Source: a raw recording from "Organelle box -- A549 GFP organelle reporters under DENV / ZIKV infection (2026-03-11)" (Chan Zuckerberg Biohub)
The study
Live A549 human lung adenocarcinoma cells, each well carrying one GFP-tagged organelle marker, were imaged in 3D every 6 h on a spinning-disk confocal, either uninfected (two replicate wells) or infected with Dengue or Zika virus.

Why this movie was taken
It is one uninfected control field (well A2) of the LAMP1 set, which has 17 control, 9 Dengue and 9 Zika fields, so that organelle and cell appearance can be compared over time. No virus was added here. Left panel: GFP-tagged LAMP1, a lysosome marker, as a maximum projection that may not span the whole cell depth, shown with gamma 0.7; the brightest parts can saturate. Right panel: label-free phase of the same field, one plane, reconstructed from brightfield. Scale 0.353 µm per pixel. There are only 4 frames, at 0, 6, 12 and 18 h after the first frame, so cells can move, divide, enter, leave or detach unseen between frames. Contrast is fixed; bleaching, drift and focus are not corrected. Virtual-stain nucleus and membrane channels are not shown. Fields of one well may overlap and are not independent replicates.

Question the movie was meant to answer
In uninfected cells, what do the LAMP1 signal, cell shape and cell number look like over 18 h, and does any of them change?

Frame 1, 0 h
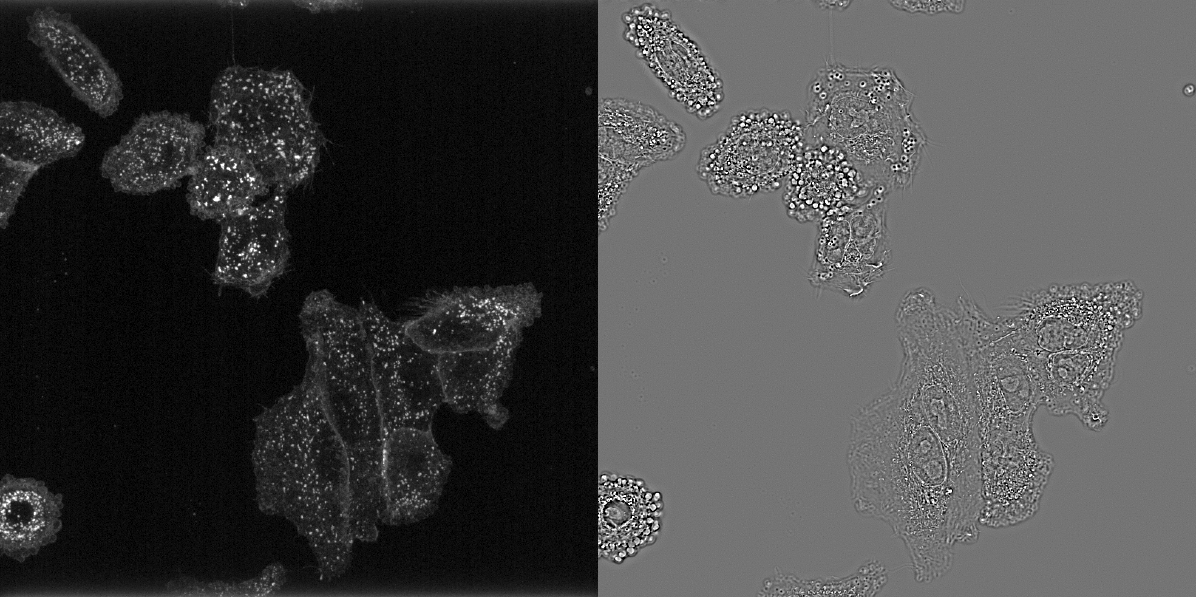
These are A549 cells, an alveolar epithelial cancer line, growing as small islands and single cells with open substrate to spread into. LAMP1 is a heavily glycosylated protein of the membrane bounding lysosomes and late endosomes. It travels from the Golgi to these compartments, partly via the cell surface, and lysosomes move along microtubules, gathering near the nucleus or dispersing outward with nutrient and signalling state. This virus-free field asks how much that system, cell shape and cell number vary on their own over 18 h.

The cells now hold many separate LAMP1 puncta, spread through the cytoplasm in the flat lower island but ringing the nucleus in the rounder cell at the left edge. LAMP1 also faintly marks cell edges, thin protrusions and cell contacts, so some tagged protein is at the plasma membrane, perhaps more because of the tag's expression; overlapping membranes would brighten contacts in projection.

The cells already differ. In the upper cluster, a compact cell and its lower neighbour carry larger, brighter LAMP1 bodies, possibly enlarged or clustered lysosomes. Several compact cells look coarsely granular in phase, with beaded margins, which could be surface blebs, vacuoles or lipid droplets. Stress or incomplete spreading could explain this, but one frame cannot tell.

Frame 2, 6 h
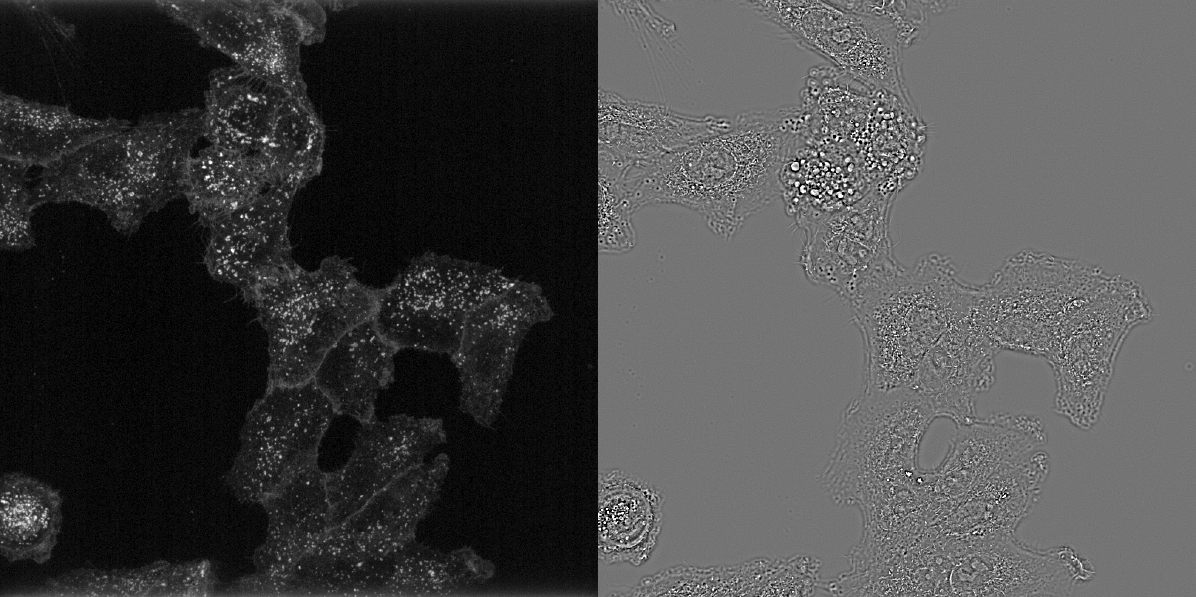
The cells are migrating and spreading, covering somewhat over two fifths of the field instead of about a third, and the two separate islands have joined into one continuous sheet, with new LAMP1-marked contacts between the upper cluster and the lower island. The lower island has rearranged: its long parallel cells are replaced by broader ones around a small opening. It holds more cells, but division and arrival cannot be told apart across 6 h.

In the upper cluster, the large flat cell with a single nucleus has given way to two smaller, vesicle-rich cells separated by a LAMP1-marked border. Division would explain this, but a neighbour could have moved in, since another cell now presses down from above. The beaded cell at the upper left is no longer there; a withdrawing edge with long fibres suggests it migrated out.

Where the rounded, beaded cell sat left of the cluster there is now a flat, finely textured one. If it is the same cell, its granularity was reversible, favouring incomplete spreading over lasting damage. The compact cluster cell remains coarsely vesicular with large LAMP1 bodies, so spreading alone does not explain everything.

Several cells in the upper part of the lower island gather lysosomes beside the nucleus, probably through dynein-driven transport along microtubules, whereas others stay dispersed. In the round cell at the left edge, puncta now cover the formerly dark centre, perhaps lying above the nucleus.

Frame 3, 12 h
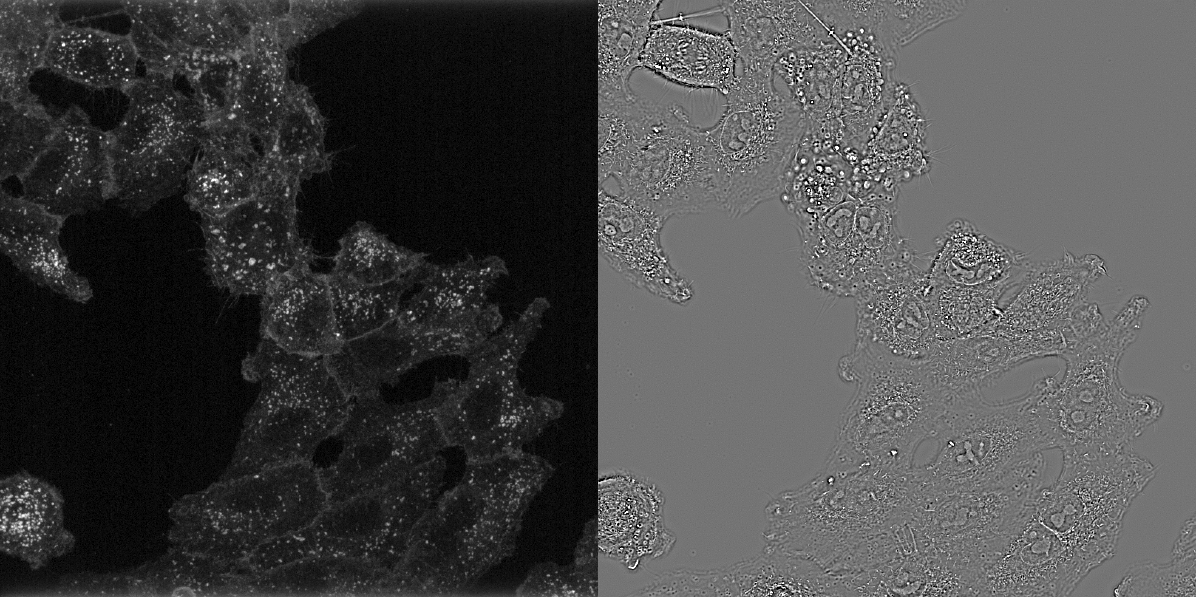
The uninfected cells keep filling open substrate and now cover well over half the field. The lower island has spread toward both sides, leaving only small gaps. Counting cells cut by the edge, roughly 17 at 0 h and 22 at 6 h have become about 30. With the 22 h doubling time reported for A549 (PMC1368995), division alone would give about 25, so arrivals probably contribute too.

One cell at the upper left is probably caught in anaphase: it is thick, held by retraction fibres, has no visible nuclear outline, and shows two facing rows of short bars, likely chromosomes, about 7 µm apart. Its LAMP1 puncta are kept out of the space between and lie mostly on the two polar sides, so both daughters would inherit lysosomes.

In the broad, flat lower cells, LAMP1 puncta remain small and dispersed. Puncta across the field are about a fifth weaker than at 0 h, so the dimming is not special to thin cells; bleaching, focus or dilution by growth could contribute. At the left edge, a cell extends a tapered protrusion with its lysosomes gathered between nucleus and tip, a polarity common in migrating cells.

The compact vesicular cell persists, its LAMP1 bodies gathered more tightly but covering less area. The cell below it still carries large bodies around what look like two nuclei, already visible at 0 h, so it may be binucleate. The coarse vesicles have thinned out in the right-hand neighbours, suggesting partial reversal, if these are the same cells.

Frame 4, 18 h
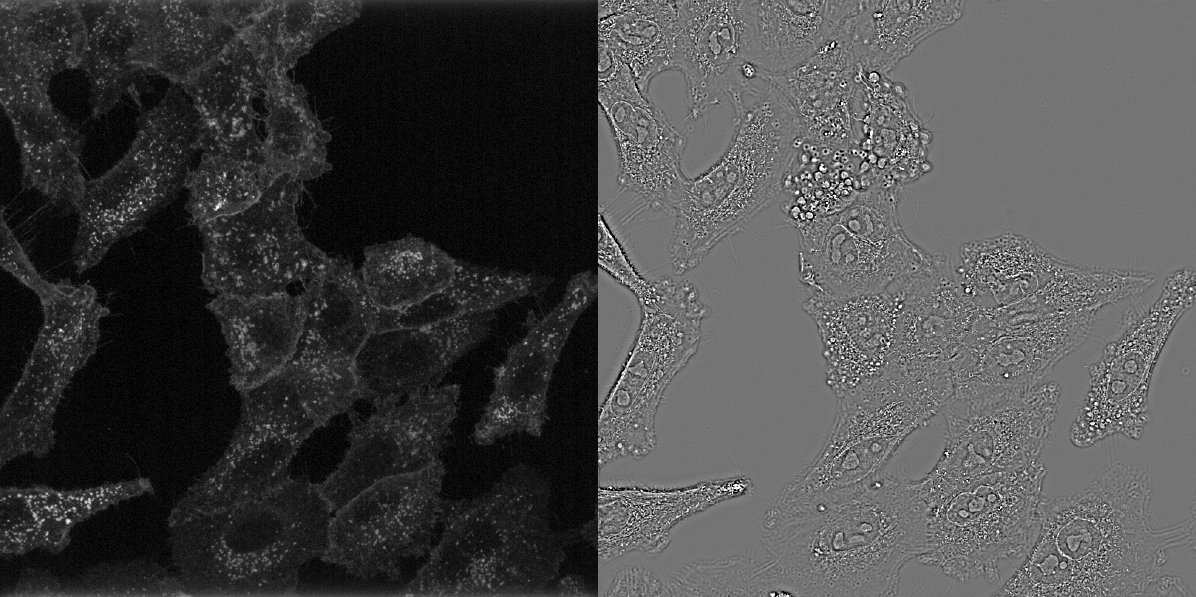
The cells remain highly motile and become more elongated, while the sheet as a whole holds together. The lower island covers as much substrate as at 12 h, but its internal gaps have enlarged and a spindle-shaped cell, probably the one with two prominent nucleoli at its edge before, now lies free beside it. Individual migration probably outpaces the pull of cell contacts there. At the lower left edge, probably the same formerly round cell now extends a long protrusion with lysosomes well into it, so rounding there was reversible. Cell number shows no clear further rise. Two spread cells with ordinary nuclei and a LAMP1-marked border now occupy the site of the probable anaphase, possibly its daughters.

The compact cell is again packed with coarse round vesicles, as at 0 and 6 h, while its bright LAMP1 bodies are fewer and dimmer. Much of that loss follows the whole field, and its neighbour below lost large bodies too, so it need not mean lysosome damage. Vesicles that persist without matching LAMP1 bodies are probably not mainly swollen lysosomes. In the right-hand neighbour, some bulges at the margin are outlined by LAMP1, as expected for plasma membrane blebs, so the recovery suggested at 12 h was not general. Stress is possible, death unproven.

Elsewhere LAMP1 stays punctate, but puncta are about a third weaker than at 0 h. The background stays level, and the likely causes are bleaching, focus or thinner cells rather than a change in lysosome number.

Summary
LAMP1 lies in the membrane bounding lysosomes and late endosomes, which microtubule motors gather near the nucleus or spread outward, so its puncta show how each cell arranges its degradative compartments as it moves. At 0 h these A549 cells formed small islands, with several compact, beaded cells and much bare substrate. By 6 h they had spread and migrated into one connected sheet, building new contacts faintly marked by LAMP1. By 12 h more cells occupied the field and the lower island had broadened, through arrival and division; one cell was probably in anaphase. By 18 h cells were more elongated, one had left the lower island and gaps inside it had enlarged, but total coverage had not fallen.

Lysosomes stayed punctate throughout, but their arrangement differed between cells: dispersed in many flat cells, juxtanuclear or extending into protrusions in others. The lower-left round cell became elongated, if it is the same cell. One compact cell kept coarse vesicles for 18 h while its large LAMP1 bodies declined steadily, partly in step with the whole field.

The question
The movie answers this partly. LAMP1 remains punctate in all four frames, with no uniform redistribution, although puncta size and position vary between cells and over time. Its brightness does change: typical puncta contrast falls by about 30% over 18 h, and by 23–32% in three other uninfected fields, including one in which cells spread little. Bleaching, focus, thinning and dilution cannot be separated, so an infected field must be compared with controls at the same time. Cell shape clearly changes: compact at 0 h, broader and joined at 6 and 12 h, more elongated at 18 h. Covered area rises from about a third of the field to roughly 60%, most of it by 12 h. Cell number, including cells cut by the edge, goes from roughly 17 to 22, 30 and 29; edge traffic and 6 h gaps prevent a division rate. Enlarged LAMP1 bodies and vesicular cells occur without added virus, and beaded cells appear in the other control fields too. How often they do was not measured.

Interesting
1. The compact cell keeps coarse phase vesicles while its large LAMP1 bodies decline. Some bulges on its right-hand neighbour are outlined by LAMP1, favouring surface blebs there, but other vesicles could be vacuoles or lipid droplets. Because puncta dim everywhere and the cell below also loses large bodies, lysosome damage is not needed. Confidence in the cause is low. Minute-scale imaging with a membrane dye, a lipid-droplet dye, galectin-3 and a caspase reporter, plus a bleaching control, would separate these.

2. Elongated cells at the left edge at 12 and 18 h carry lysosomes into their protrusions. Lysosomes may be delivered toward the leading edge for adhesion turnover, or simply fill the available cytoplasm. I am moderately sure of the arrangement, but migration direction is unknown. Faster tracking, a cytoplasmic volume marker and Arl8 or kinesin-1 depletion would test this.

3. Fine fibres remain at the upper left at 6 h, near where a beaded cell lay at 0 h, with faint LAMP1 threads. They could be retraction fibres, possibly bearing migrasomes, or a neighbour's protrusions. Confidence is low; frequent imaging with tetraspanin-4 and an adhesion marker would tell.

